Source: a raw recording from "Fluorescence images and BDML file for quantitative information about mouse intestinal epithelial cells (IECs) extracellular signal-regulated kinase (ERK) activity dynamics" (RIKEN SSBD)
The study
ERK activity was imaged in mouse small-intestinal epithelium, in a living mouse and in organoids, using the nuclear FRET sensor EKAREV-NLS. Organoid experiments pair a 5-frame baseline with a 30-frame run after adding TPA, EGF or a kinase inhibitor. Only part of the study is available, so many baselines lack their treatment run.

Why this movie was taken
It is the baseline before EGF stimulation of an organoid in Matrigel, EGF-starved for 24 h and pretreated for about 60 min with 10 µM CP-724714 (ErbB2 inhibitor). Nothing is added during the movie. Two-photon imaging, 840 nm. Left, grey: sensor brightness (CFP+FRET), showing nuclei. Right: FRET/CFP ratio, blue (0.69, lower ERK activity) to red (1.61, higher), dimmed by brightness; the range is specific to this movie. Top: maximum projection of 19 planes 4 µm apart, ratio from the brightest plane. Bottom: plane 12 alone. 0.497 µm/pixel; 5 frames, 60 s apart, 0 to 4.0 min. Background subtracted, lightly smoothed; drift not corrected. Channel order is inferred. Colour outside nuclei (debris, autofluorescence) does not report ERK.

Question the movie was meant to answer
Before EGF is added, what is the FRET/CFP ratio in the nuclei of this organoid, how does it vary between cells, and does it change over 4 min?

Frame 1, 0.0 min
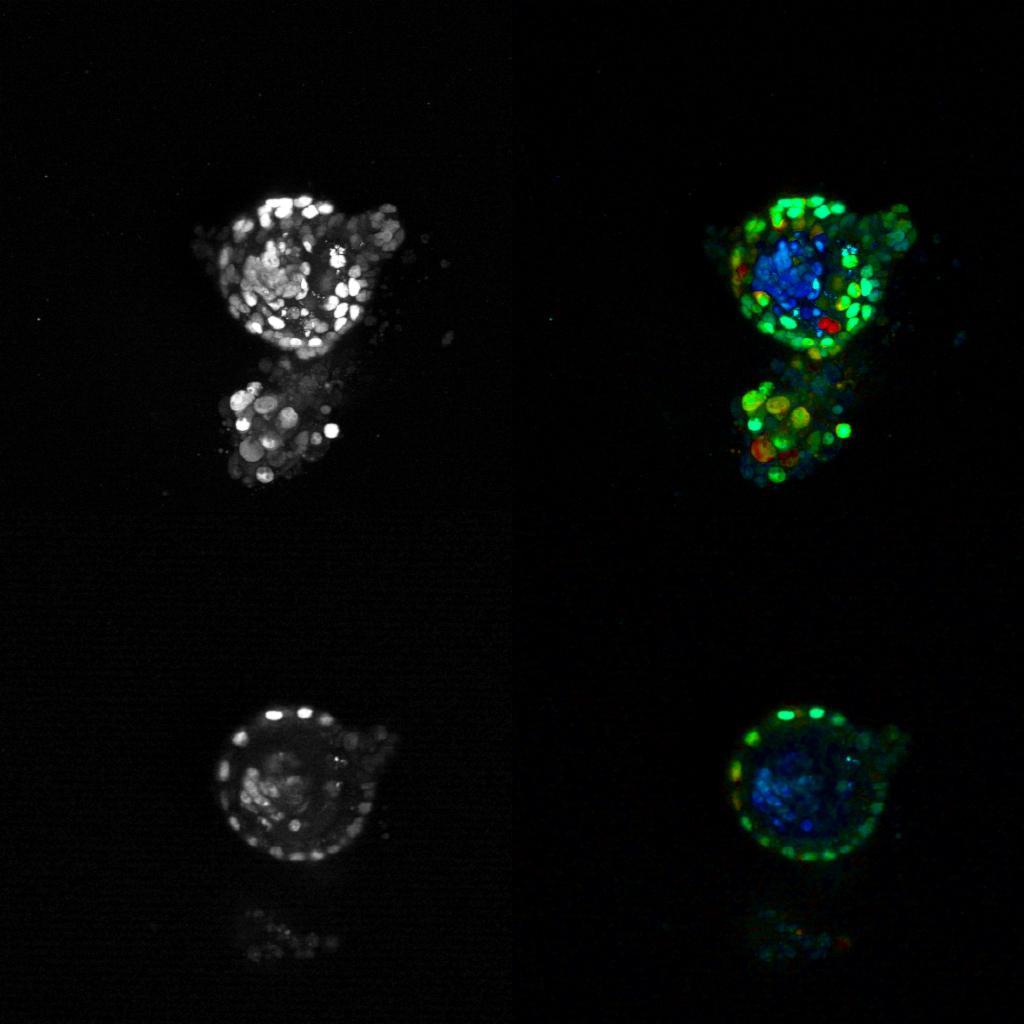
This organoid is a closed, single-layered intestinal epithelium: in plane 12, evenly spaced nuclei ring a lumen, apical side inward. A small lateral protrusion may be a crypt-like bud. Normally, intestinal cells receive EGF-family ligands through EGFR and its partner ErbB2, which drive Ras, Raf, MEK and ERK to support proliferation and survival. Work in intestinal organoids attributes steady basal ERK activity largely to ErbB2 and transient pulses to EGFR. When ERK phosphorylates EKAREV, the sensor folds and FRET rises. EGF added later will test how much response survives ErbB2 inhibition.

After 24 h without EGF and about an hour of CP-724714, most wall nuclei sit at mid-scale ratios, with a few higher ones scattered among them. ERK activity is therefore uneven between cells, though the ratio alone does not say how much is residual signalling, and one frame cannot separate pulses from stable differences. Material packed in the lumen has the lowest ratios; it is probably shed, dying cells, where sensor degradation or autofluorescence could mimic low ERK. The adjoining cluster, with large, rounded nuclei of very mixed brightness and ratio, lacks an orderly wall and may be degenerating, so the intact ring is the safer ERK readout.

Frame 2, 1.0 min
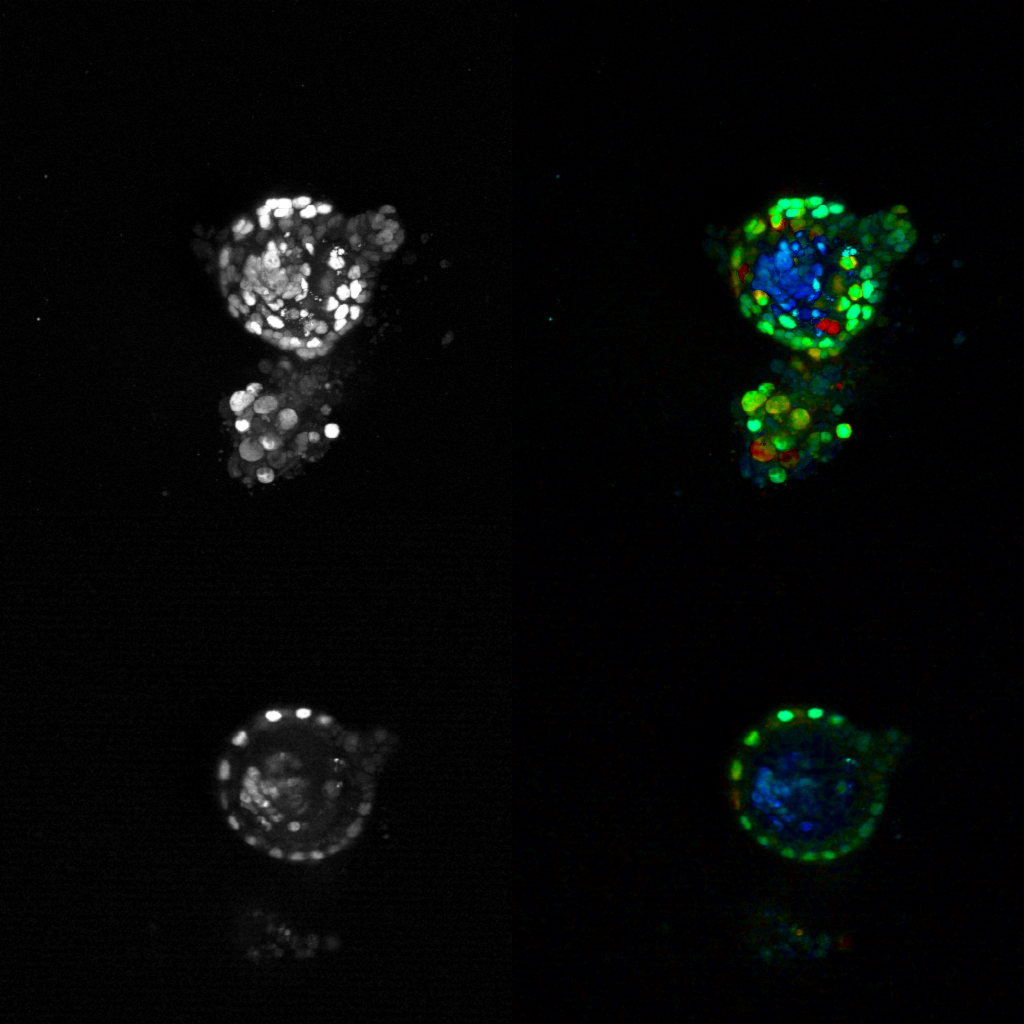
ERK activity holds its pattern across most of the epithelium in this minute: wall nuclei in plane 12 stay near a ratio of 1.1, and the outliers remain high, including the adjacent pair near the side facing the cluster and a nucleus on the opposite flank. Most cell-to-cell differences therefore outlast one sampling interval, as expected if each cell's balance of MEK activity and phosphatases sets its own level. A minute is still too short to rule out pulses, which last 20 to 30 min in cultured mammary epithelium [PMC6387119]. The high pair is missing from plane 12, so it lies at another depth and could be in the wall or among shed cells.

One cell does change. On the flank opposite the bud, two nuclei lie side by side in the projection, and the inner one rises from about 1.15 to 1.25 across its whole area at nearly unchanged brightness, while its partner stays near 1.17. This may be the start of an ERK pulse. Narrow higher-ratio rims on a few other nuclei are different: ERK activity is unlikely to vary so sharply within one nucleus, so slight movement or overlap with a neighbour at another depth is likelier. The luminal material remains low and the neighbouring cluster mixed, with no visible collapse of the wall.

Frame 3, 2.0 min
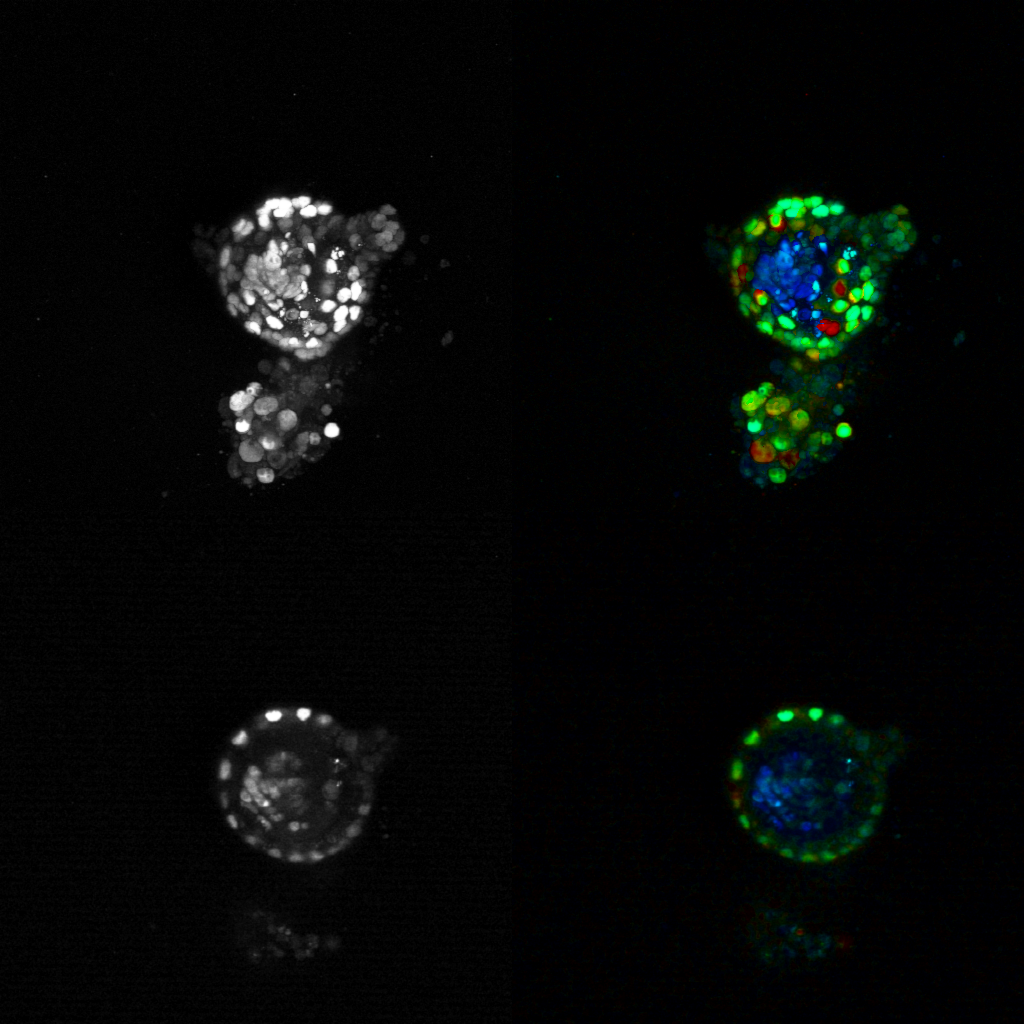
Most of the epithelium still holds its ERK activity steady without EGF: wall nuclei stay near 1.1 in plane 12, and the high pair remains at or above the top of the scale. In the side-by-side nuclei on the flank opposite the bud, the inner one climbs further, to about 1.32, in an unchanged outline, while its partner stays near 1.17. Two successive rises across a whole nucleus make this the clearest candidate for an ERK pulse so far. A dim nucleus within the plane 12 ring on the same flank reads about 1.4, so at least one moderately high cell belongs to the epithelium; it lies several micrometres from the high nucleus seen on that flank in the projection.

Cells on the bud side are now moving. Two bright nuclei shift about 2 to 3 µm toward the organoid's centre in projection within the minute, while the fragmented, low-ratio body beside one of them, probably an apoptotic cell, stays put. A faint, moderately raised signal between the moving nuclei becomes a compact, brighter, high-ratio core at the same time. ERK can phosphorylate the sensor within minutes, but with brightness, outline and neighbours all changing, movement of a different cell or plane into view is the likelier cause.

Other edge contrasts fit overlapping nuclei. The luminal cells and neighbouring cluster show no coordinated change.

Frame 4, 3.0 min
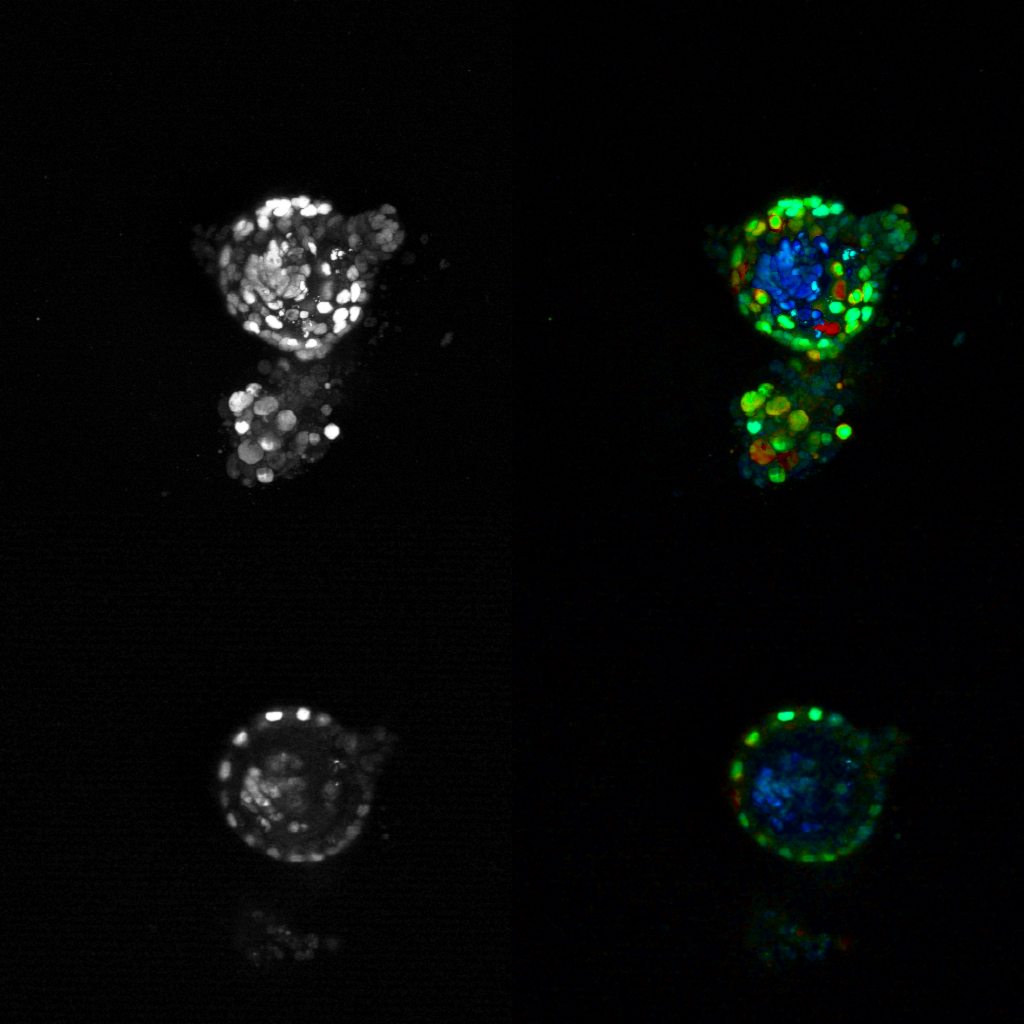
The epithelium keeps its uneven but mostly steady ERK activity, with plane 12 wall nuclei still near 1.1. The inner of the two side-by-side flank nuclei holds at about 1.33, as a pulse plateau would, and the edge of its partner now starts to rise, to about 1.28 in plane 12, while the partner's core stays near 1.16. That edge could be a first sign of change in the partner or overlap with its raised neighbour. The high pair persists, but the high nucleus on the same flank in the projection has slipped to about 1.5, so not every outlier is a fixed set point. There is no broad rise across groups of neighbours.

The bud-side nuclei keep moving toward the organoid's centre in projection, by about 2 and 3 µm in this minute, while the fragmented body beside one of them stays still. In intestinal organoids nuclei average about 0.4 µm/min in crypts during interphase and about 1 µm/min on their way to mitosis [PMC5702049], so these are fast; displaced or detaching cells, or a local contraction, could do this, and the projection cannot tell whether they have left the wall. The raised signal between them stays high but stretches, as does the high pair, so an ERK pulse there remains unproven.

The luminal cells stay low, and the cluster's nuclei largely keep their individual ratios.

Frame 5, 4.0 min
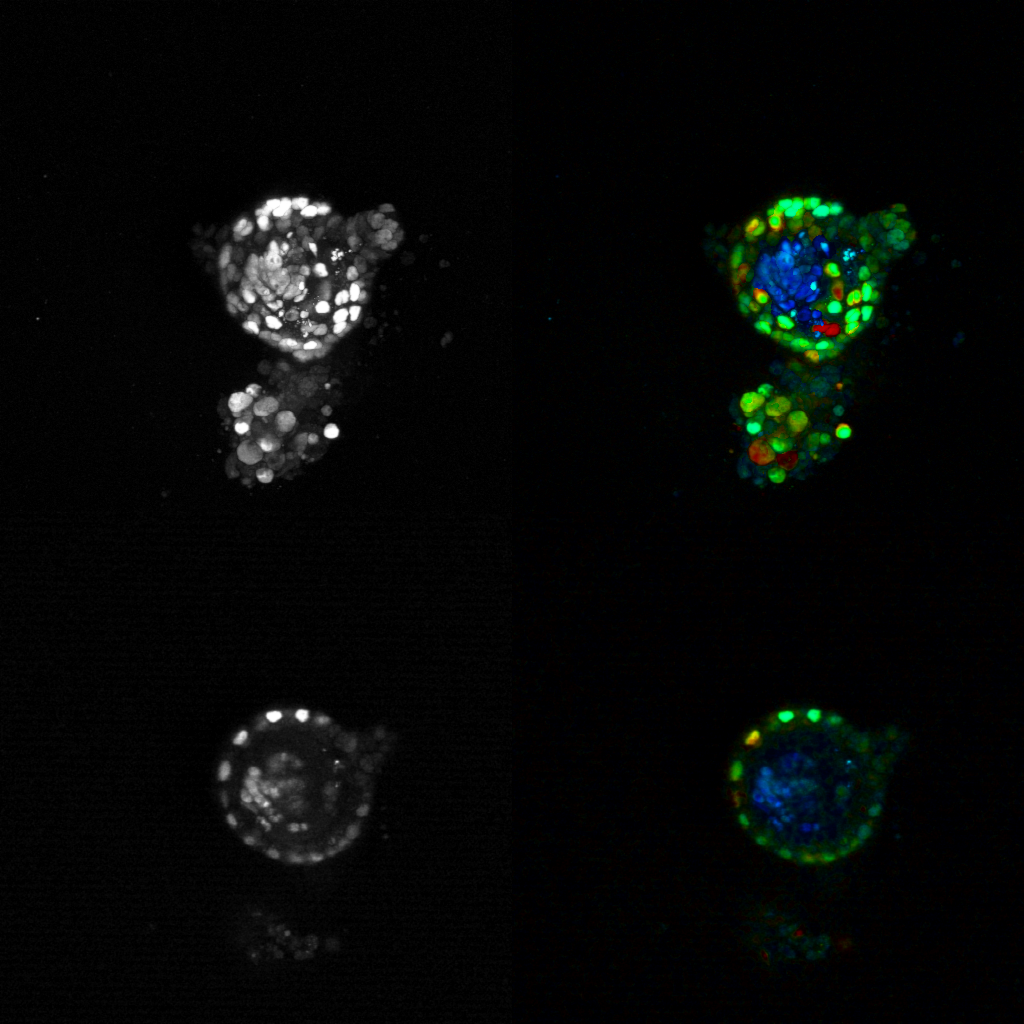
The epithelium ends the baseline with its ERK activity uneven but, in most cells, steady: plane 12 wall nuclei remain near 1.1 and the high pair persists. Without EGF and with ErbB2 inhibited, the tissue shows no collective rise or fall, so a broad increase after EGF would stand out.

The exception is the pair of side-by-side nuclei on the flank opposite the bud. The outer one jumps from about 1.17 to 1.38 in both plane 12 and the projection, across its whole nucleus and with nearly the same outline and brightness; the edge that had begun to rise a minute earlier is still its highest part. Its inner neighbour, raised for the previous three minutes, falls to about 1.25. Successive ERK pulses in touching cells would look like this, and in other epithelia shed EGF-family ligands carry ERK activity to adjacent cells [PMC6387119]; EGFR itself is not the inhibitor's target. One pair cannot show a relay, though: the rise could be independent, and the inner nucleus is seen only in projection. No wider group of cells joins in.

On the bud side, one bright nucleus moves another 2.5 µm while its companion slows to under 1 µm, and the raised signal between them shrinks and dims, favouring movement in depth. The luminal cells stay low and the cluster stays mixed. Four minutes cannot separate lasting set points from slow pulses, or show how much ErbB2 inhibition lowered this baseline.

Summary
This organoid is a closed intestinal epithelium around a lumen. EGF-family ligands normally act through EGFR and ErbB2 to drive Ras, Raf, MEK and ERK, and ERK phosphorylation of EKAREV raises its FRET/CFP ratio. Here EGF has been absent for 24 h and ErbB2 inhibited for about an hour, although intestinal epithelium also makes its own EGFR ligands [PMC8327171], so some signalling may remain.

From 0.0 to 4.0 min most wall nuclei stay near a ratio of 1.1, with a few persistently high ones, including the pair near the side facing the cluster. On the flank opposite the bud, two side-by-side nuclei change in turn: the inner rises from 1.15 to about 1.33 by 2.0 to 3.0 min and falls to 1.25 at 4.0 min, when the outer jumps from 1.17 to 1.38. On the bud side two bright nuclei travel about 9 and 6 µm toward the organoid's centre in projection, mostly after 1.0 min; a signal between them that reads high at 2.0 and 3.0 min and shrinks at 4.0 min is probably movement in depth. Material in the lumen, probably shed cells, stays low. The adjoining cluster stays mixed and shows no obvious collapse. No rise spreads through a wider group of cells.

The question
The movie answers this in relative terms. Read from the ratio map, most wall nuclei in plane 12 lie between 1.0 and 1.2, with a median near 1.1 and a few at 1.3 to 1.4; luminal material lies at about 0.73 to 0.88. The high pair sits at the 1.61 limit of the scale, so its true ratio, and any change in it, is hidden. Variation between cells is clear. The population barely moves: leaving out the outer flank nucleus, thirteen plane 12 wall nuclei average 1.10 at 0.0 min and 1.12 at 4.0 min. Individual cells do change, by about 0.2 in each of the two flank nuclei. Another high nucleus on that flank falls from the limit to about 1.4, though it is dim. Absolute ERK activity and the inhibitor's effect cannot be judged without calibration and matched controls.

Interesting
1. Two touching flank nuclei rise one after the other. This could be ligand passing from cell to cell, independent pulses, or sister cells with similar timing. The rises are clear; the link between them is a guess from one pair. Image for an hour with and without an EGFR inhibitor or a blocker of ligand shedding.

2. Bright bud-side nuclei move at up to 3 µm/min, beyond the roughly 1 µm/min average of nuclei heading to mitosis in intestinal organoids [PMC5702049]. I favour displaced or detaching cells, with low confidence, because projection hides their depth. Test with a membrane marker, a caspase reporter and full z-stacks.

3. The high pair stays at the top of the scale for all five frames. They could be a distinct cell type, cells with slow ERK pulses, or stressed or shed cells. The persistence is clear; its cause is not. Add a MEK inhibitor, then stain for phospho-ERK, cell-type markers and cleaved caspase-3.

4. Luminal material stays low. Shed cells may have lost ERK signalling, or sensor breakdown and autofluorescence may mimic this. I favour dying cells, with low confidence in the ERK reading. Test with a death dye, a non-phosphorylatable sensor and sensor-free organoids.

